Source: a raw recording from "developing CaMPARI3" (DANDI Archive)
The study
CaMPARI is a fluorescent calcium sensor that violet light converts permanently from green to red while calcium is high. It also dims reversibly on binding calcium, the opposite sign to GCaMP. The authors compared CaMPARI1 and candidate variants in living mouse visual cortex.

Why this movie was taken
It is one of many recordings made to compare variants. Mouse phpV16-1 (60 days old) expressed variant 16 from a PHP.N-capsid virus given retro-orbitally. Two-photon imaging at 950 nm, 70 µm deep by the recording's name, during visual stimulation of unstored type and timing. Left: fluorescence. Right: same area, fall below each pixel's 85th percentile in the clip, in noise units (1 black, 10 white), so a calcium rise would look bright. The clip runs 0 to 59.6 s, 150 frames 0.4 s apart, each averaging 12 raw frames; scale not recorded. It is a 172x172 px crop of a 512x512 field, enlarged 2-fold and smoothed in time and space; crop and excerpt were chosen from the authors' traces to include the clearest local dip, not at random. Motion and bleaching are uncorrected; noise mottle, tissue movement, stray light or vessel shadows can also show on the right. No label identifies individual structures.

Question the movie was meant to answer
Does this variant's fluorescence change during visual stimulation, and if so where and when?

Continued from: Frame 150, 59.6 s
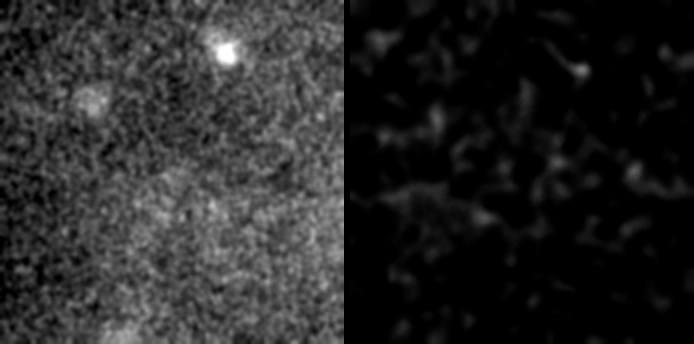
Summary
CaMPARI variant 16 reports neuronal activity by inversion. Firing lets calcium in through voltage-gated channels, the sensor's calmodulin binds it and the green form dims; pumps and buffers then clear calcium and brightness returns. Three probable somata sit in dim superficial neuropil, and none dims evenly through its body.

The strongest deficit straddles one flank of the upper soma from 0 s, peaks at 10.0 s, weakens and reshapes from about 20 s, and is gone by 38 s as that flank fills in with signal. The soma's total signal is up to a fifth lower around 14 s than at 8.8 s, and dips again at 31.2 to 31.6 s, but the loss is always lopsided. From 36.4 s deficits instead lie along its lower margin and opposite flank, and under the left soma. The neuropil drifts by about a tenth of a soma's width between 8 and 34 s, which accounts for those lower-margin deficits but for only about a quarter of the flank deficit; change in depth is the likeliest remainder. The neuropil dims broadly but weakly, most at 7 to 9 s, and again near 49 to 50 s and 57 s.

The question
The movie answers the question only partly. Fluorescence does change, but I cannot attribute any change to visual stimulation. In the upper soma, one side loses up to about two thirds of its signal while the other side gains. For comparison, a soma recorded deeper in the same mouse dims by 20 to 29% throughout its body, as calcium entry would predict, though its cause is also unproven. The neuropil dimming is broad, the somata do not follow it, and at 30 to 34 s neuropil brightens while the upper soma briefly dims. Such opposite changes suit movement in depth. Gratings alone can also darken a calcium-blind marker in two-photon imaging of mouse visual cortex, probably through blood-vessel dilation [PMC12119086]. Without stimulus times, even a real transient could not be called visual. This is not evidence that variant 16 fails: the original CaMPARI does dim in some visual cortex neurons during gratings [PMC9871923], and small signals here could be hidden by noise, motion or averaging.

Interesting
1. The upper soma's flank brightens in steps from about 21 to 39 s, more than the shared drift explains. A tilt or depth change of the brain, or slow calcium clearance from a process against the cell, could do this. I am fairly confident that position changed, but not that it is the whole cause. Registration to a depth stack, with an inert second fluorophore and records of running and pupil size, would test this.

2. Central neuropil is dim for the first 12 s, deepest near 7 to 8 s, and brightens by 14 s; briefer dips follow near 49 and 57 s. Many axons or dendrites may have been active together, or vessels may have dilated. Confidence in the dimming is fair, in its cause low. Repeated trials aligned to stimulus and behaviour, with vessel imaging and a calcium-blind marker, could separate these.

3. Few somata are bright at this depth, and the left one looks faintly ring-like at 20.0 s. They may be layer 1 interneurons, whose NDNF class has been imaged at 40 to 80 µm in mouse cortex [PMC6226614], though sparse viral expression or noise is also possible. Confidence is low for identity and the ring. Depth stacks, a nuclear stain and interneuron markers such as NDNF would test both.

